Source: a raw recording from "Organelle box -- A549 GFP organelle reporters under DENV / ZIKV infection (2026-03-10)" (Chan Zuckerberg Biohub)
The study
Live A549 human lung adenocarcinoma cells, each well carrying one GFP-tagged organelle marker (NPM1, H2BC21, ACTB, SLC3A2 or G3BP1), were imaged in 3D every 6 h on a spinning-disk confocal in two uninfected wells, one Dengue-infected well and one Zika-infected well. The collection allows each marker to be compared across these conditions.

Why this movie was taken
It is one uninfected control field (well B2) of the H2BC21 set, which has 31 control, 16 Dengue and 16 Zika fields. It was not chosen for what it shows and may be uneventful. Left: GFP-H2BC21, a chromatin marker, as a maximum projection that may not span the cells' whole depth, with gamma 0.7; the brightest parts can saturate. Right: label-free phase, one plane, reconstructed from brightfield. Scale 0.353 µm per pixel. Only 4 frames, at 0, 6, 12 and 18 h after the first, so cells can move, divide or detach unseen between them. Filming began a few hours after virus was added to the infected wells; this well is uninfected. No correction for bleaching, drift or focus was added. Fields of one well may overlap and are not independent replicates.

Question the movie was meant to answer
Without infection, what do the nuclei, their chromatin signal, and the cells' number, shape and position look like at each time point, and does anything change over 18 h?

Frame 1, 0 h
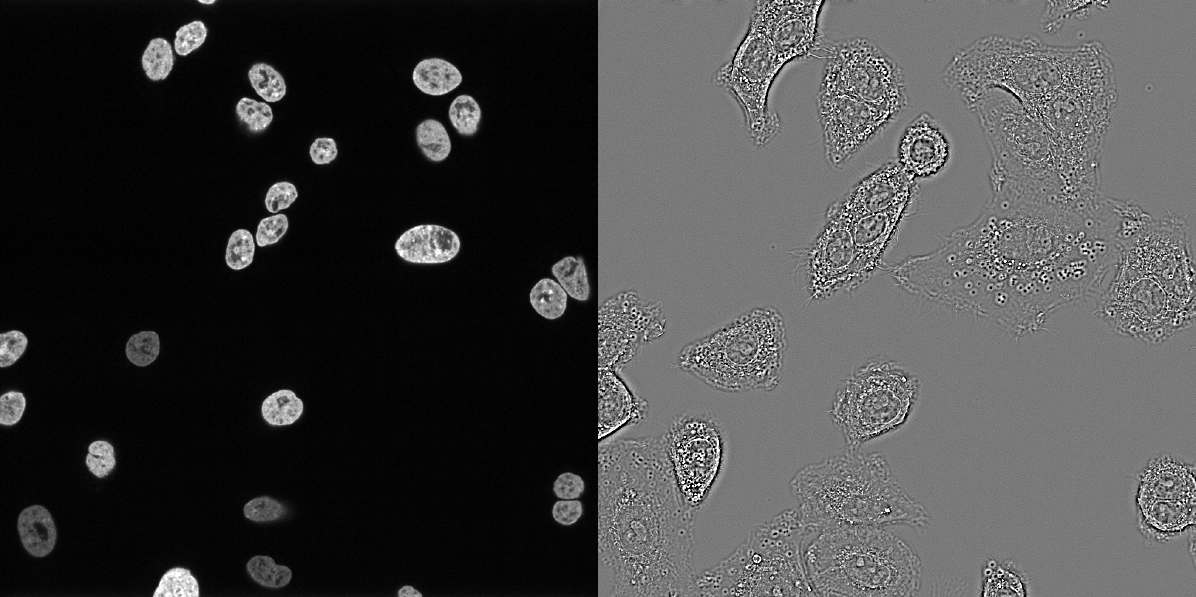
These A549 lung adenocarcinoma cells package their DNA around nucleosomes, and the GFP-tagged H2B built into those nucleosomes makes the marker a map of chromatin density. Nucleoli contain little chromatin and so appear as dark holes, while compacted heterochromatin shows as bright spots and rims. In cycling cells the same label would reveal mitosis as condensed chromosomes. This uninfected field sets the baseline of growth, movement and chromatin organisation against which Dengue- or Zika-infected cells can be compared.

At 0 h the population is sparse, adherent and apparently healthy. About 27 nuclei, some cut by the field edge, are all in interphase, with nucleolar holes and no condensed chromosomes or fragments. Most have smooth, oval outlines, but not all: a compact cell at the lower left has a nucleus split partway by a deep cleft, and a flat cell at the bottom has a notched, two-lobed one. The cells sit singly or in small clusters with open substrate between them, so they have room to spread and divide. Two small, closely paired nuclei in a compact cell body near the edge may be recent daughters or one binucleate cell.

The cells also differ from one another. One very broad, vesicle-rich cell carries a nucleus about twice the typical area, possibly in G2 or polyploid. Several flat cells have dimmer H2B, from lower expression, thinner chromatin or incomplete depth coverage. One small round cell keeps interphase chromatin, so it is probably weakly attached rather than in mitosis.

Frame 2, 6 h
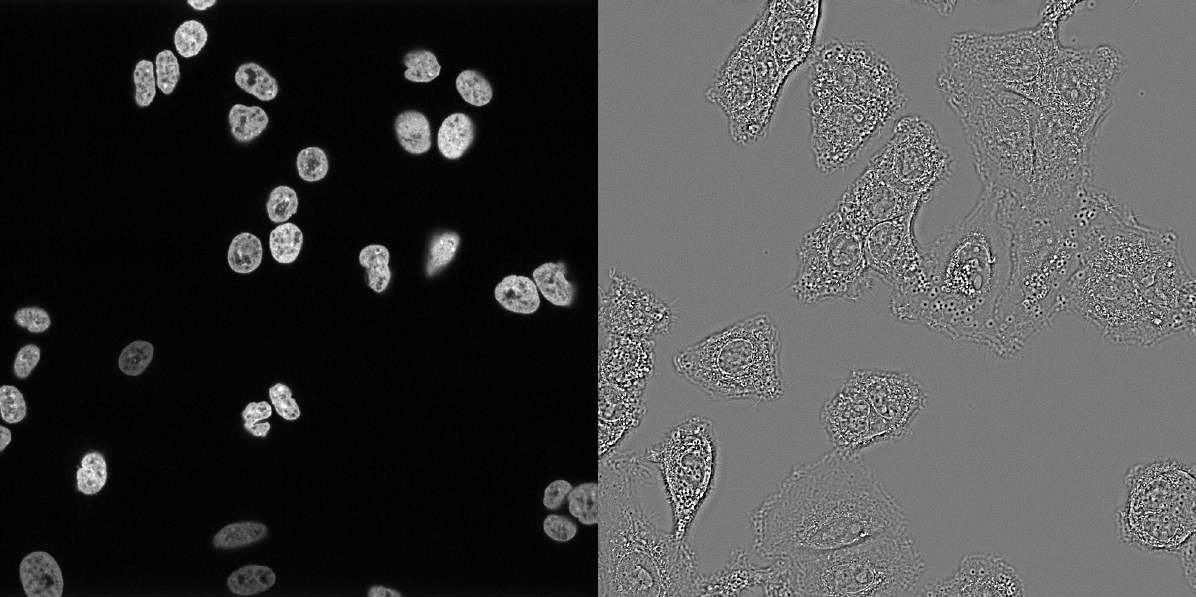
The population is cycling: several cells probably completed mitosis unseen within these 6 h, since nuclei rise from about 27 to 33 with no condensed chromosomes in either frame. The clearest case is the giant cell. Two nuclei of ordinary size, one bilobed and one blurred, now occupy its place in what look like two adjoining cells. Its large nucleus may therefore have been in G2 rather than stably polyploid, though ploidy remains untested.

The isolated cell below it became two adjoining cells with small, deeply lobed nuclei, probably daughters whose envelopes re-formed around incompletely fused chromosome masses. The upper-left pair became three nuclei, and the upper-right trio four. Extra nuclei at the left and right edges may have migrated in.

The small round cell spread into the neighbouring cluster and its nucleus broadened, supporting weak attachment earlier, although recent division also fits. The closely paired nuclei still share a compact body, so binucleation remains possible. I see no clear cell death.

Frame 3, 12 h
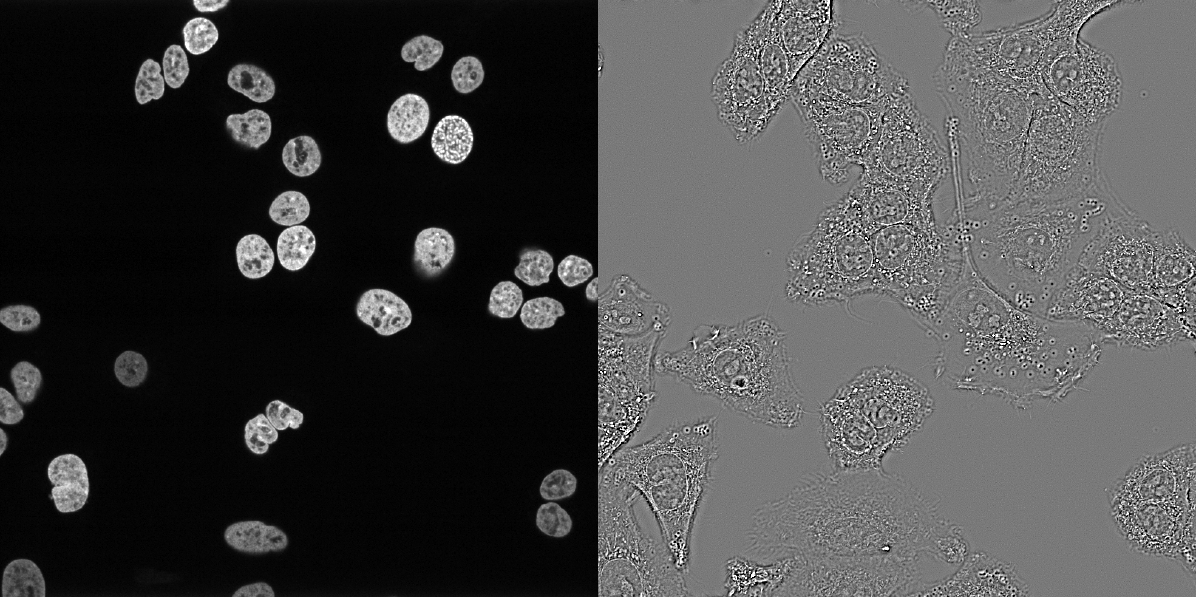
The cells continue to cycle, and for the first time one is caught entering mitosis. In the upper-right group, H2B in one nucleus has gone from fine-grained to coarse, bright threads filling a smooth, round outline. The chromosomes are probably condensing in prophase, with condensin compacting chromatin inside a largely intact envelope. The cell is still flat, and the even pattern argues against apoptotic clumping.

At the right, two large nuclei have given way to four smaller ones in a tight cluster, so both cells probably divided unseen, although migration from the edge is possible. The total stays near 34 because other nuclei left the field.

The giant cell's two presumed daughters are growing and separating. The bilobed nucleus has expanded by well over half and smoothed, and its cell has moved away behind a broad lamella, apparently trailing a long thin tail. Nuclear import and chromatin decompaction after mitosis probably drive this expansion. At the lower left, the clefted nucleus enlarges from about 160 to 270 µm² while its cell spreads from a compact teardrop into a flat triangle, so flattening probably contributes alongside growth. A flat, dim-H2B cell at the bottom also gains nuclear area and H2B signal, as a cell approaching division might, though a focus change could add to this.

The lower lobed pair remains lobed, so not every irregular nucleus rounds up within 6 h. At the bottom edge, a compact granular body with almost no H2B and no nucleus is now visible. It may be a dying cell, an anucleate fragment or debris.

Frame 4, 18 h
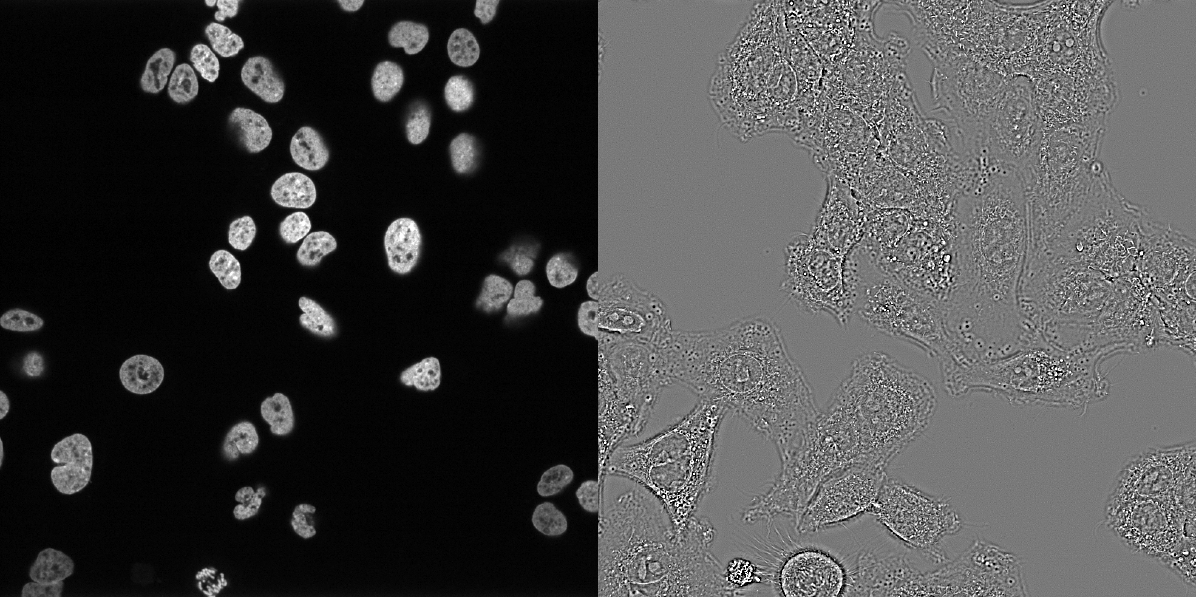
The population keeps proliferating: visible nuclei rise from about 34 to 45, probably mostly through unseen mitoses with some migration. The cell in prophase at 12 h has probably finished dividing. Its upper-right group now has six nuclei instead of four, so a neighbour probably divided too. The four smaller nuclei have even H2B with few nucleolar holes, which fits early G1, although incomplete depth coverage could hide nucleoli. In the central trio, the lower two nuclei have been replaced by two smaller pairs. The migrating giant-cell daughter has probably divided as well: two smaller nuclei flank its former position, each with about half its projected H2B.

At the bottom edge, a cell has rounded up on retraction fibres with H2B in separate condensed chromosomes, probably in prometaphase. The granular, almost H2B-free body beside it has contracted from an elongated shape into a small ball, so it is probably a dying cell or cell fragment.

The lower lobed pair has probably smoothed in place. The new, small, fragmented-looking pair below it lies where the dim-H2B cell was; that nucleus is gone, and the pair's combined H2B matches it, so these are probably its lobed daughters.

In the crowded right cluster, three nuclei that were textured at 12 h are now dimmer, blurred and indented, with few nucleolar holes. They have probably been deformed and shifted partly out of the imaged depth as neighbours pack together, rather than having lost chromatin. Lobed nuclei thus occur here without infection.

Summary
A549 cells build GFP-H2B into nucleosomes, so the marker maps chromatin through the cell cycle: textured interphase nuclei with nucleolar holes, condensed mitotic chromosomes, then re-formed daughter nuclei. At 0 h about 27 interphase nuclei sat in sparse, adherent cells. By 6 h there were about 33, and the giant cell and the isolated cell below it had each been replaced by two adjoining cells, probably daughters of unseen mitoses. At 12 h the count was about 34. One nucleus was probably in prophase, and one giant-cell daughter had enlarged its nucleus and migrated, apparently trailing a long tail. By 18 h about 45 nuclei were visible, cell groups had merged into broader sheets, and a rounded cell on retraction fibres was probably in prometaphase. Two smaller nuclei, each with about half the projected H2B, flanked the migrating daughter's former position, so it had probably divided again. A new lobed pair lies where a flat, dim-H2B cell lay at 12 h; that cell's nucleus is gone and the pair's combined H2B matches it, so it probably divided. The older lobed pair above had probably smoothed in place.

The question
The movie answers this partly. Most uninfected nuclei are smooth or gently lobed, with textured chromatin and nucleolar holes, in all four frames, but a few are deeply indented at every time point. The clear changes are more nuclei (about 27, 33, 34 and 45), greater cell coverage (from a little under half of the field to nearly two thirds) and contact, and cell movement. Condensing or condensed chromosomes appear only at 12 and 18 h. Lobed or clefted nuclei in all four frames show that irregular shape alone does not indicate infection. At 18 h several nuclei in crowded regions are also dim and blurred, probably from displacement out of the imaged depth; similar nuclei appear in other uninfected fields, so dimming alone does not indicate infection either. One granular, almost H2B-free body, present at 12 h and rounded up by 18 h, is the only possible death. Six-hour gaps leave most divisions and lineages inferred, and edge traffic makes the counts imprecise. One field cannot show what is typical, and uncorrected focus, depth and bleaching limit intensity comparisons.

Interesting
1. Probable newborn nuclei are deeply lobed at 6 and 18 h; the first pair stays so at 12 h and has probably smoothed by 18 h. This could mean chromosome masses fused incompletely after segregation, or envelope defects. The lobing is clear, its cause uncertain. Imaging every few minutes with lamin and DNA markers would test it.

2. A single nucleus at the lower left, already deeply clefted at 0 h, roughly doubles its projected area by 18 h without visible division. Most of the increase, from about 160 to 270 µm², comes between 6 and 12 h, when its cell flattens and spreads. In mesenchymal stem cells and other adherent cells, nuclear projected area follows cell spreading (PMC4177564), so flattening probably contributes; growth through S and G2, or polyploidy after failed mitosis, could add to it. The wider area is certain, the mechanism is not. A FUCCI cell-cycle reporter, DNA quantification and full-depth volumes would separate these.

3. Two closely paired nuclei at the lower right stay together in a compact body throughout, sometimes beside a third, while their centres drift from about 9 to 14 µm apart. They could be a binucleate cell from failed cytokinesis, or daughters that remained in contact. Persistence is likely, binucleation only possible. A membrane marker and longer tracking would decide.

